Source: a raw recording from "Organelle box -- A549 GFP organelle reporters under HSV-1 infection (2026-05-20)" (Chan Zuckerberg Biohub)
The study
Live A549 human lung adenocarcinoma cells, each well carrying one GFP-tagged organelle marker, are left uninfected or given mCherry-tagged herpes simplex virus 1 (HSV-1) at MOI 3 and imaged every 3 h on a spinning-disk confocal.

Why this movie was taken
It is one of 16 infected fields with this marker, beside 9 uninfected control fields (well A2), in a collection covering several organelles; it was not chosen for what it shows. Four panels of one field: top left, GFP-GOLGA2 (Golgi apparatus marker), a maximum projection that may not span the cells' whole depth; top right, label-free phase reconstructed from brightfield, one plane; bottom left, the virus's mCherry, which fills infected cells, one plane; bottom right, Hoechst (DNA), one plane. 8 frames, at 0, 3, 6, 9, 12, 15, 18 and 21 h after virus was added; 0.349 µm per pixel. Contrast is fixed, with gamma 0.7, and the brightest parts can saturate. Bleaching, drift and focus are not corrected. Cells can move, divide or detach unseen between frames, and fields of one well may overlap.

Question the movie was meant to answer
Do the Golgi marker, cell shape, nuclei and viral mCherry signal change over 21 h after virus is added, and if so when and in which cells?

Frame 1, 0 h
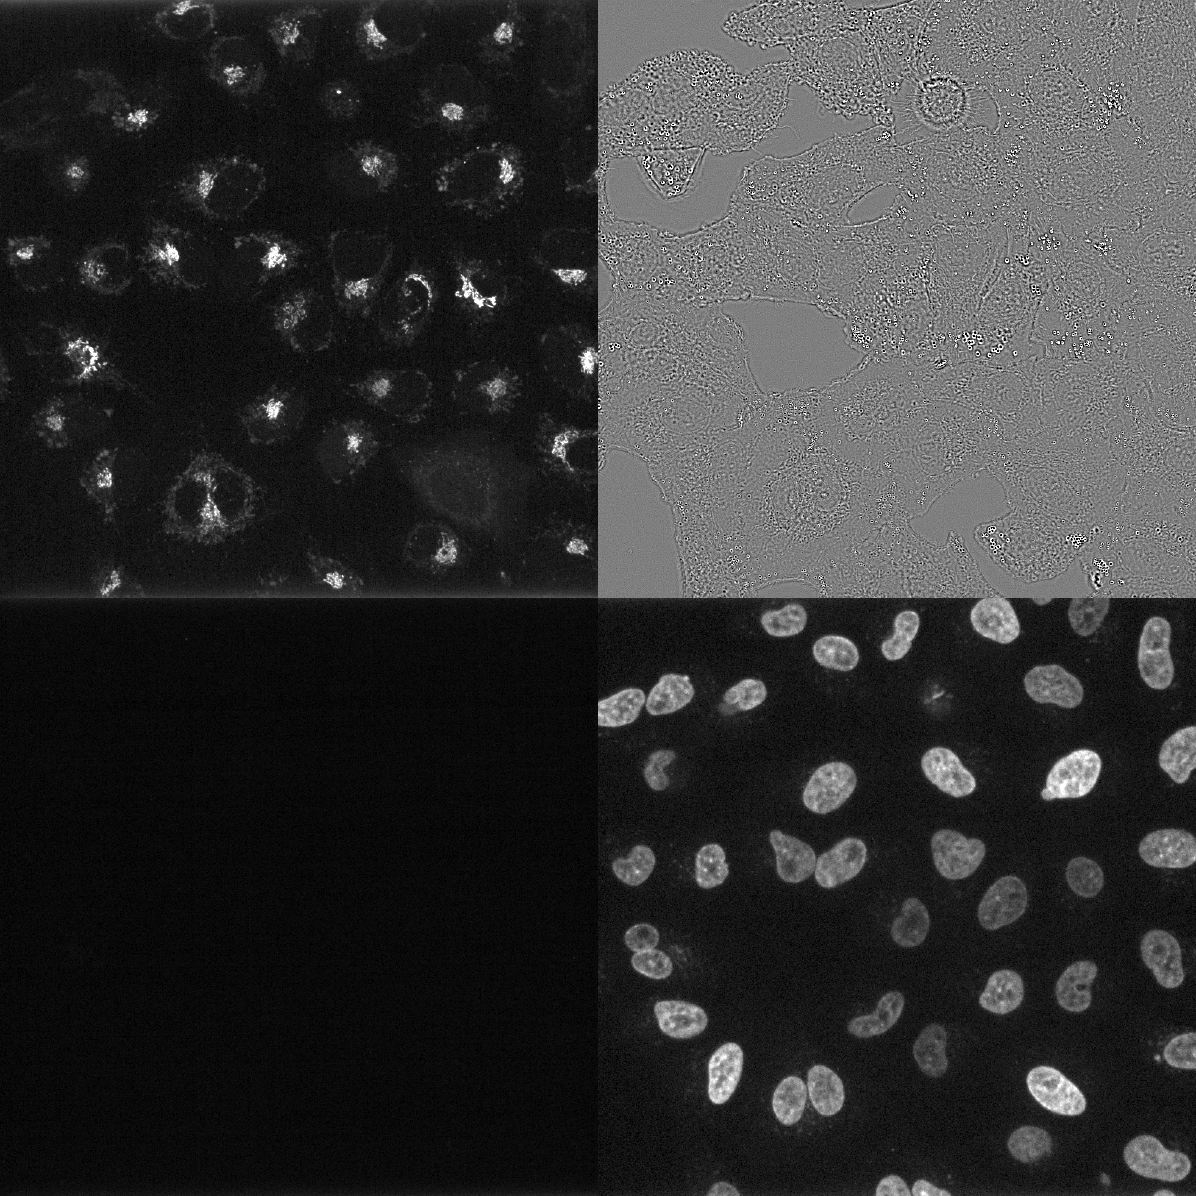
These A549 lung epithelial cells form a nearly confluent, well-spread sheet with a few cell-free gaps. GOLGA2 (GM130) is a cis-Golgi matrix protein that helps tether incoming vesicles and link cisternae into a ribbon. In interphase, dynein and microtubules normally gather that ribbon beside the centrosome, where it processes secretory and membrane proteins. HSV-1 depends on this pathway: its genome replicates in the nucleus, while its glycoproteins mature through the Golgi and its capsids acquire their final envelope from trans-Golgi or endosomal membranes. In other work, late infection fragments the Golgi, so the experiment asks whether and when that happens here relative to viral mCherry expression.

At 0 h the cells look uninfected. No mCherry rises above background, as expected before viral genes are expressed, and most cells hold a compact GOLGA2 cluster against one side of the nucleus. Baseline varies: some Golgi curve along the nucleus or have scattered puncta, one large cell, probably binucleate, keeps its Golgi between two nuclei, and another shows mostly diffuse GFP. Nuclei are smooth or indented, with textured interphase chromatin. One rounded cell has only a small condensed DNA signal and little organised Golgi, so it is probably in mitosis, though a dying cell is possible.

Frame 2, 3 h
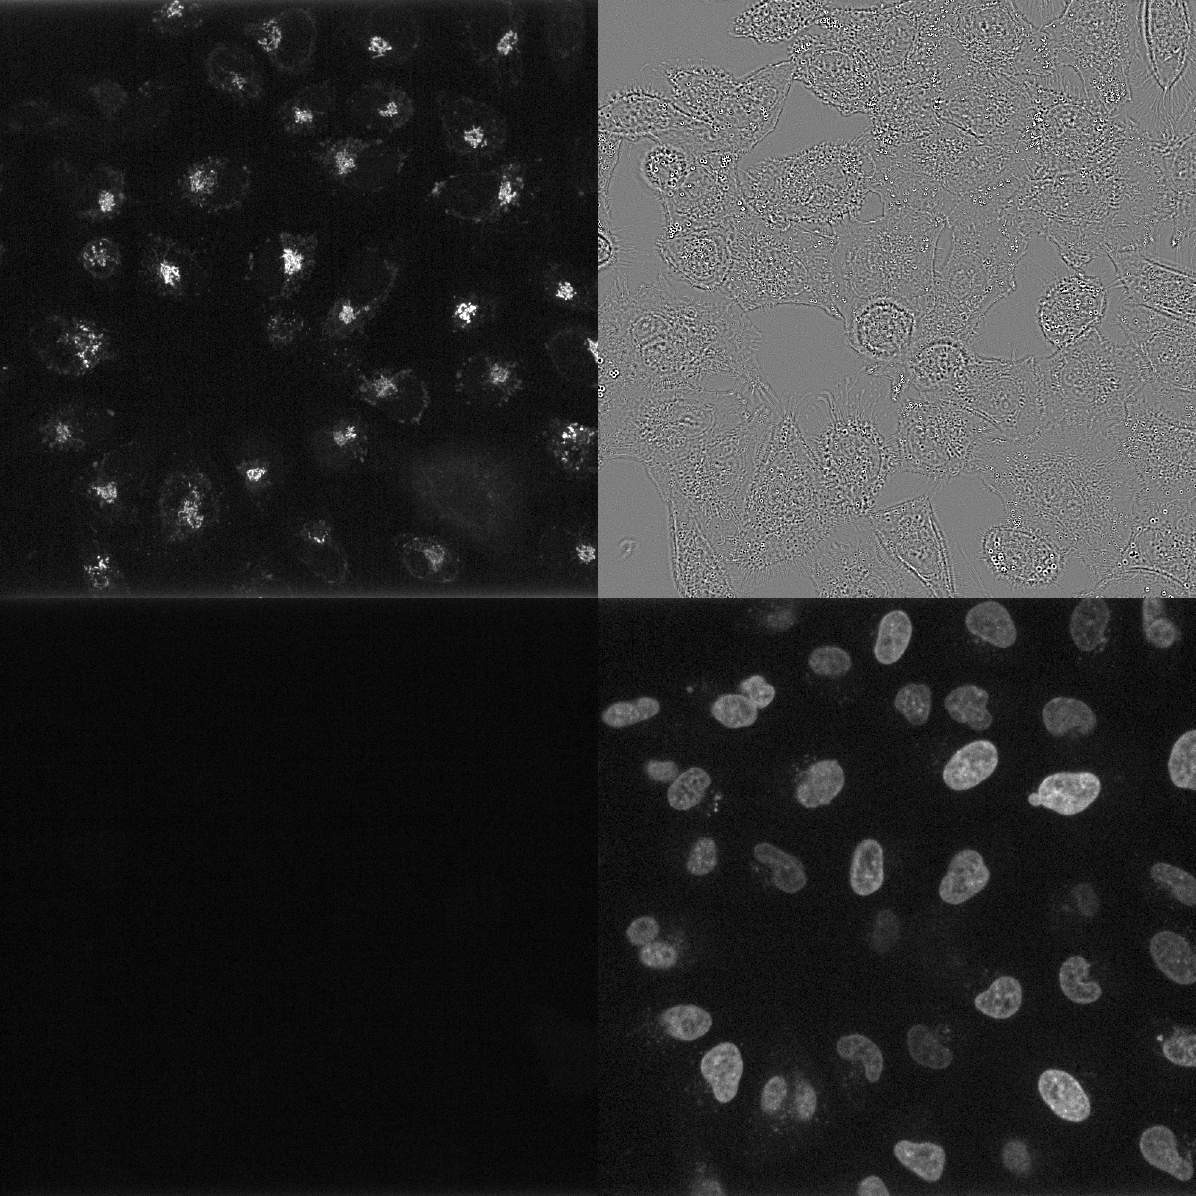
The cells are changing shape when viral mCherry is only just appearing. Several that were spread at 0 h have pulled in their margins and rounded up, and some leave fine retraction fibres on the substrate, so actomyosin contraction and loss of adhesion probably now outweigh spreading. At least some are not mitotic, because an oval nucleus persists, though dim where rounding has probably lifted it out of the focal plane. Three uninfected fields stay flat and spread at this time, while two other infected fields also hold rounded cells. That favours an effect of the virus or its inoculum over imaging stress, although most of these cells show no clear mCherry yet.

One cell at the right edge is already faintly mCherry-positive, the first infected cell to declare itself, and its curved juxtanuclear Golgi has broken into coarse puncta. The left-edge cell with two small touching nuclei has also scattered its GOLGA2, without detectable mCherry. A few rounded cells hold puncta too, but most cells keep a compact juxtanuclear Golgi.

The rounded cell with condensed DNA has been replaced by two smaller nuclei, each with its own Golgi cluster, supporting mitosis over death: it probably divided and its daughters rebuilt their Golgi. Hoechst is dimmer overall; uninfected fields dim as well, though less, so bleaching explains part of it.

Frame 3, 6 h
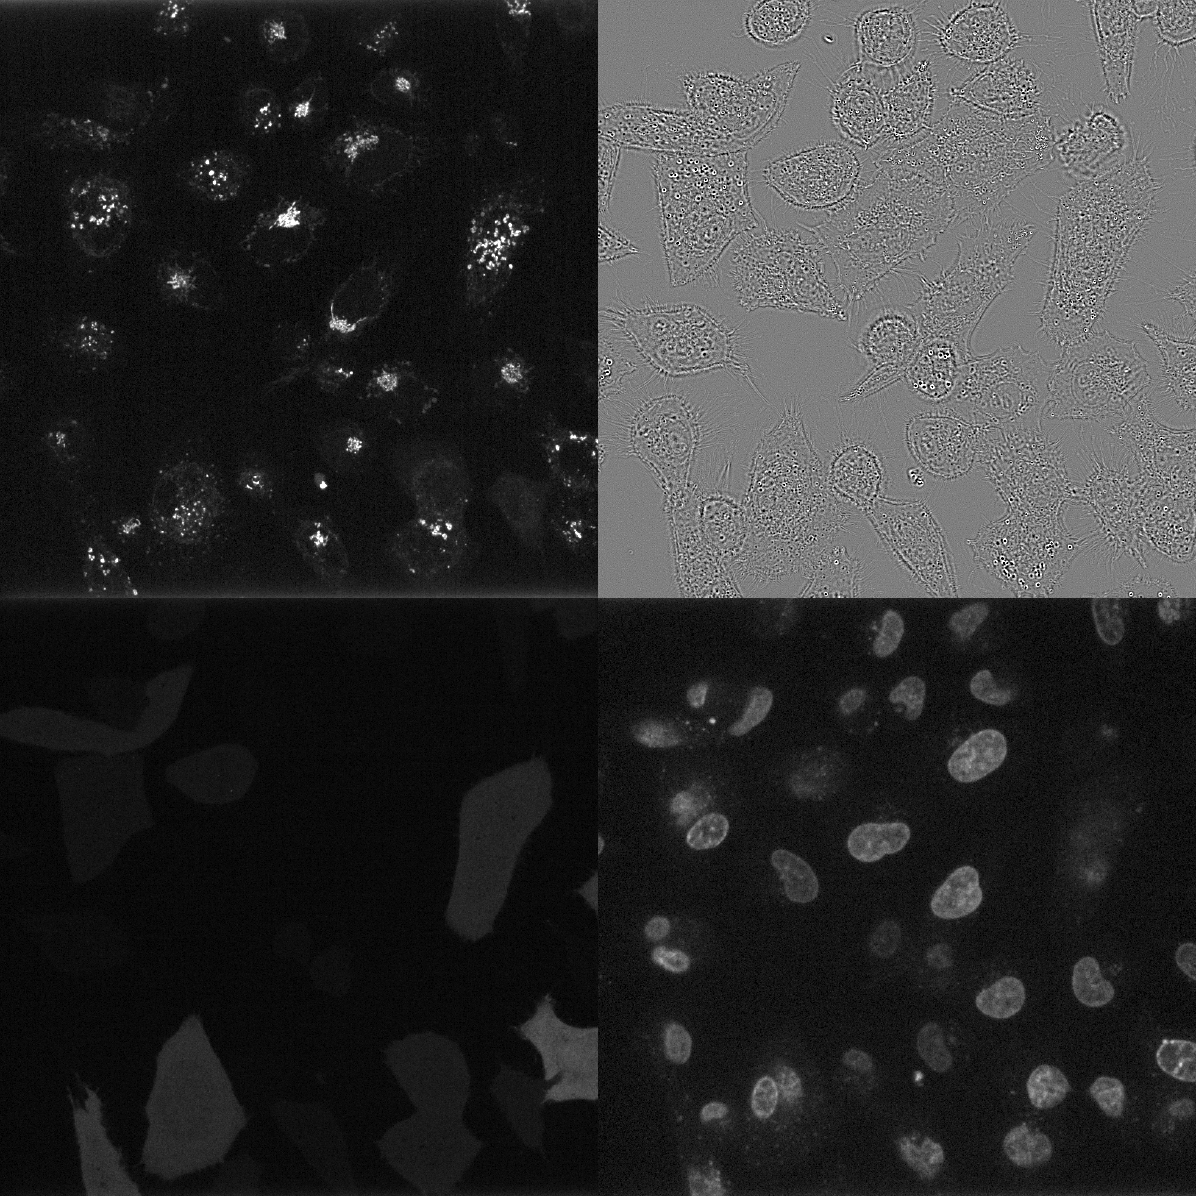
Viral gene expression is spreading, and Golgi breakup largely tracks it. mCherry fills cells covering about a third of the cell area, at very different levels, so infection is asynchronous, probably reflecting differences in virus dose and host state; similar spread at this MOI is known from other HSV-1 reporter work [PMC7948757]. The tall cell beside the large gap now scatters GOLGA2 as coarse, bright puncta, and the right-edge cell that was faint at 3 h, now among the brightest, has puncta spaced around its nucleus. Most dark cells keep one compact cluster, and uninfected fields show no such breakup, so infection is favoured over a field-wide stress. There are exceptions: the scattered left-edge cell has barely detectable mCherry, and one scattered rounded cell has none. Breakup can therefore precede visible reporter. The virus may disrupt microtubules or promote membrane scission; neither is visible here.

In that right-edge cell, Hoechst is concentrated at the nuclear rim and in patches, consistent with replication compartments displacing host chromatin. The tall cell's nucleus is dim and hazy, but defocus could explain that.

The large cell with diffuse GFP has probably divided: its single nucleus has been replaced by two smaller ones in separate mCherry-positive bodies, so at least one cell seems to have completed division despite infection.

The sheet keeps pulling apart. Several rounded cells lack clear mCherry while some strong expressers stay spread and angular, so rounding does not simply follow detectable viral expression.

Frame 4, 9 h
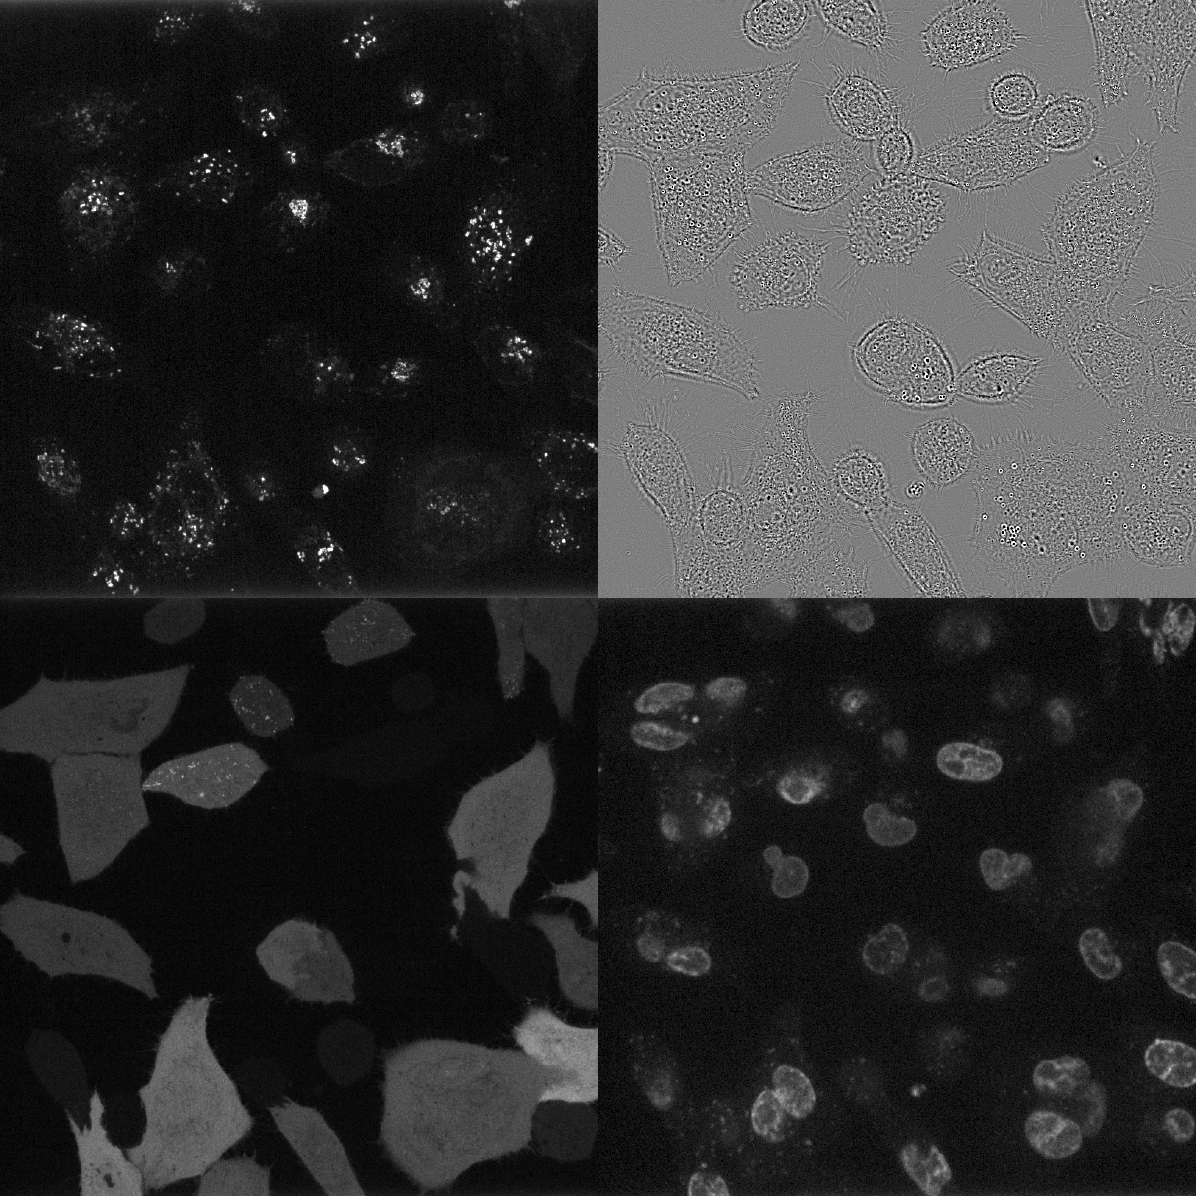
Viral gene expression is accelerating and spreading. Cells already positive at 6 h carry more mCherry, many that were faint or dark now show it, and positive cells cover about three fifths of the cell area against a third before. This fits asynchronous infection better than a fixed subset of susceptible cells.

Some infected neighbours are probably fusing. Near the lower right, three positive bodies, a stacked pair and a dimmer angular cell beside it, have given way to one broad body with even mCherry, three clustered nuclei and faint, dispersed GOLGA2. The DNA signal of the nuclear group is close to that of the three nuclei together, so none has been lost. At the upper left, a dim area between positive cells has filled in around three nuclei. Viral gB, gD and gH/gL on the cell surface can drive fusion, but overlap or respreading remains possible.

Golgi scattering is becoming general, but it does not wait for the reporter. The spread cell at the left edge, newly bright, already had scattered GOLGA2 at 3 and 6 h, when mCherry was absent or barely detectable. The contracted left-centre cell has lost most of its compact cluster while still dark. Other dark cells, including a rounded one beside the upper-centre cell, keep a compact cluster. More nuclei show Hoechst at the rim and in strands around dark interiors, the pattern made when replication compartments push host chromatin outward [PMC6832731]. Several positive cells contain bright mCherry puncta, perhaps lysosomal accumulation or viral protein aggregates.

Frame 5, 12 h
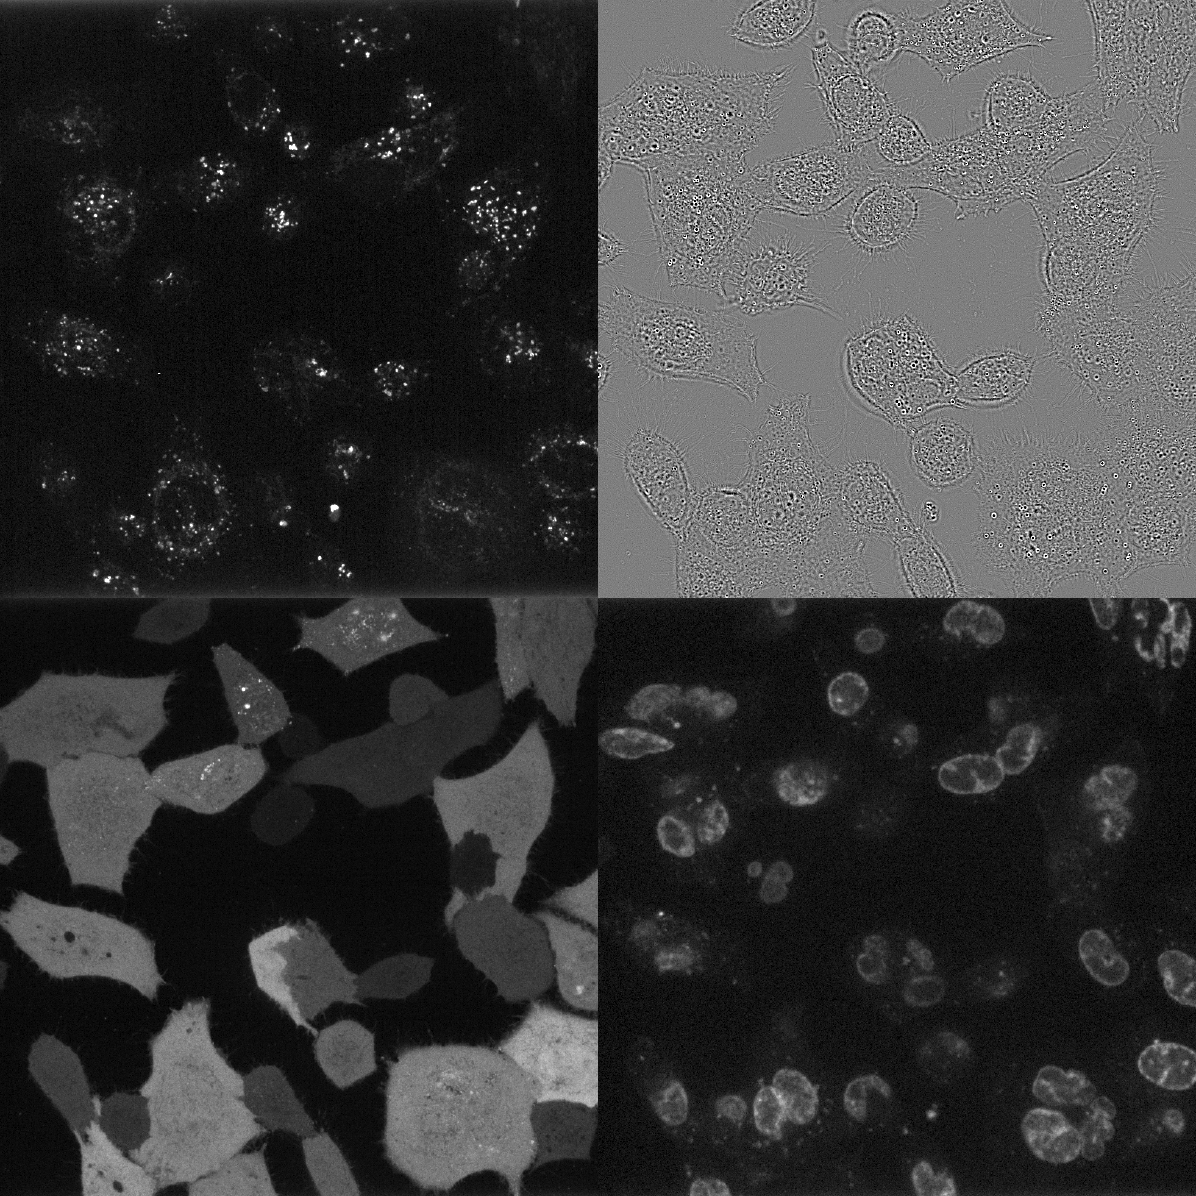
Nearly every cell in the field now expresses viral genes. Cells that were faint or dark at 9 h, including the broad upper-centre cell and several rounded ones, show weak mCherry, while earlier expressers have brightened further; the left-centre cell and a small rounded cell near the top remain dark. Late onset could reflect delayed primary infection or spread from neighbours.

Golgi ribbons are now broken across the field. Almost none of the bright GOLGA2 signal lies in large clusters, whereas uninfected fields keep about nine tenths of theirs in such clusters. The upper-centre cell, which held one compact cluster at 9 h as its mCherry first appeared, now has about a dozen separate puncta still grouped on one side. GOLGA2 puncta in the bright lower-left-centre cell ring its paired nuclei, as they already did around the nucleus of the bright right-edge cell at 6 h, and other cells show fainter rings, so Golgi remnants probably redistribute around nuclei.

Fusion looks selective. The central touching pair keeps a sharp, jagged border between very different mCherry levels, so their cytoplasms have not mixed. The broad upper-centre cell now has two adjacent nuclei and even mCherry, and a rounded neighbour is no longer distinct, so fusion or respreading could explain it. The lower-right body remains multinucleate.

Several contracted cells have respread, so early rounding was partly reversible. mCherry puncta have enlarged and gathered near nuclei in some cells, favouring aggregation or lysosomal accumulation.

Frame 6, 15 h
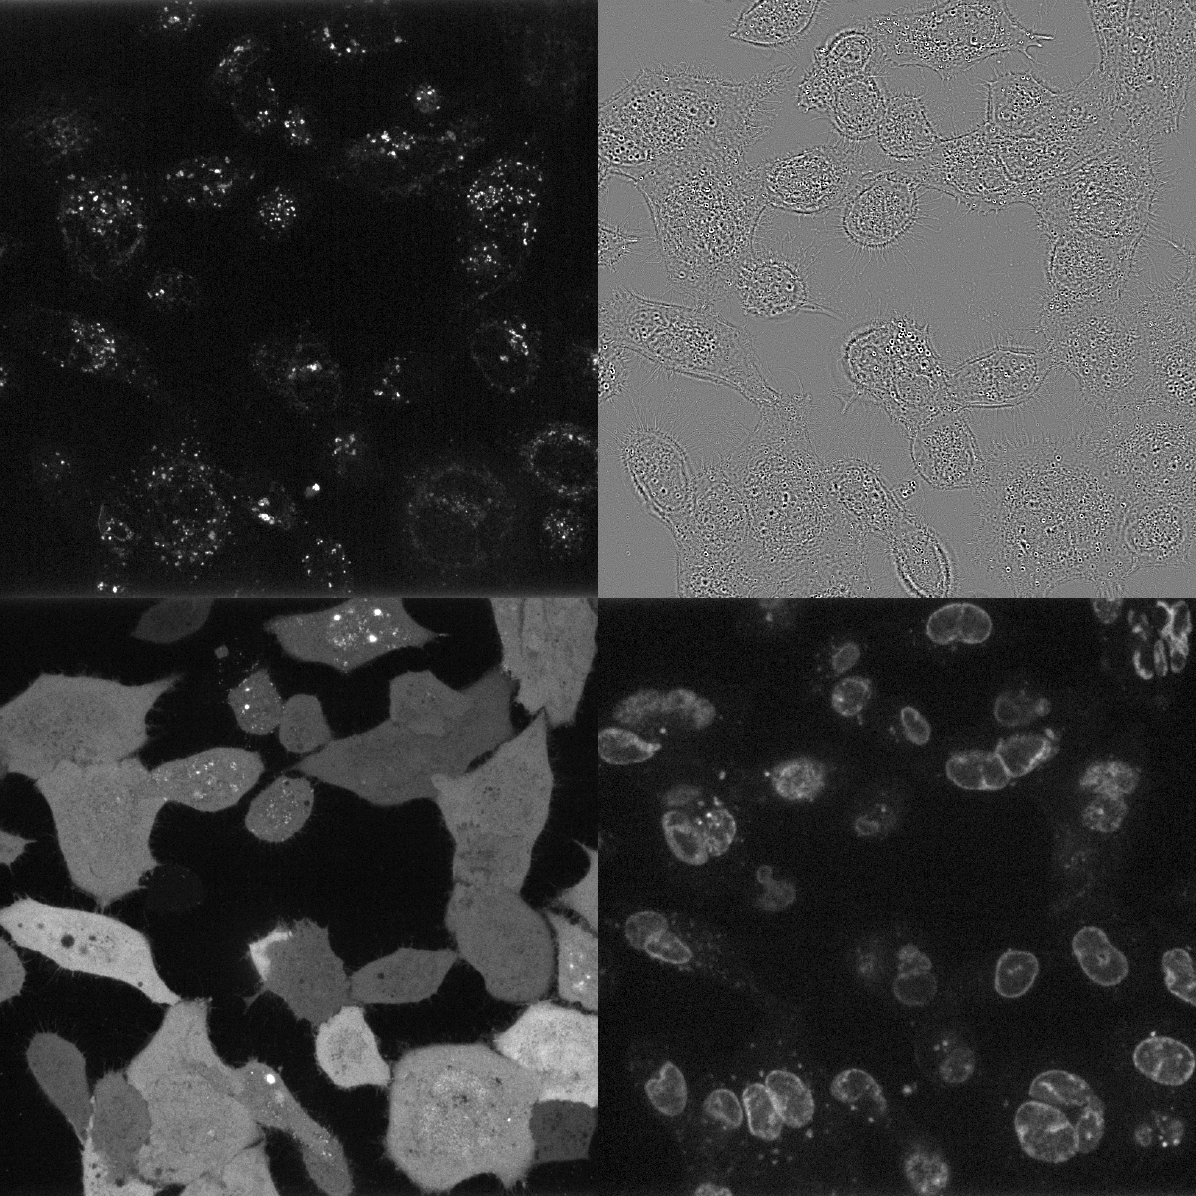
The late-infected cells are catching up in viral expression. mCherry more than doubles in the broad upper-centre cell and rises in its rounded neighbours, whereas several early expressers have nearly plateaued, though the bright left cell keeps climbing. One contracted left-centre cell shows only a trace, and a small rounded cell near the top still shows none, so a few cells lag.

GOLGA2 now outlines the nucleus in more cells. The right-side cell that held clustered spots at 12 h has a partial ring, and the multinucleate lower-right body has a faint ring around its whole nuclear group. Golgi membranes may be collecting around swollen nuclei, or GOLGA2 may be moving onto nuclear-envelope or ER membranes. The lower-right ring needs caution: that body includes the cell that had diffuse GFP from the start, and uninfected cells with diffuse GFP also show a faint nuclear rim.

In the tall right-hand cell, the dim inset has almost matched its surroundings, but this looks like catch-up expression and not fusion: faint jagged edges can still be traced, phase still shows a separate rounded outline, and the inset keeps its own group of GOLGA2 puncta. The central pair keeps its sharp border, but its brighter partner shows only a sliver, probably retracted or overlapped. mCherry aggregates enlarge in the top cell and newly appear in a late expresser.

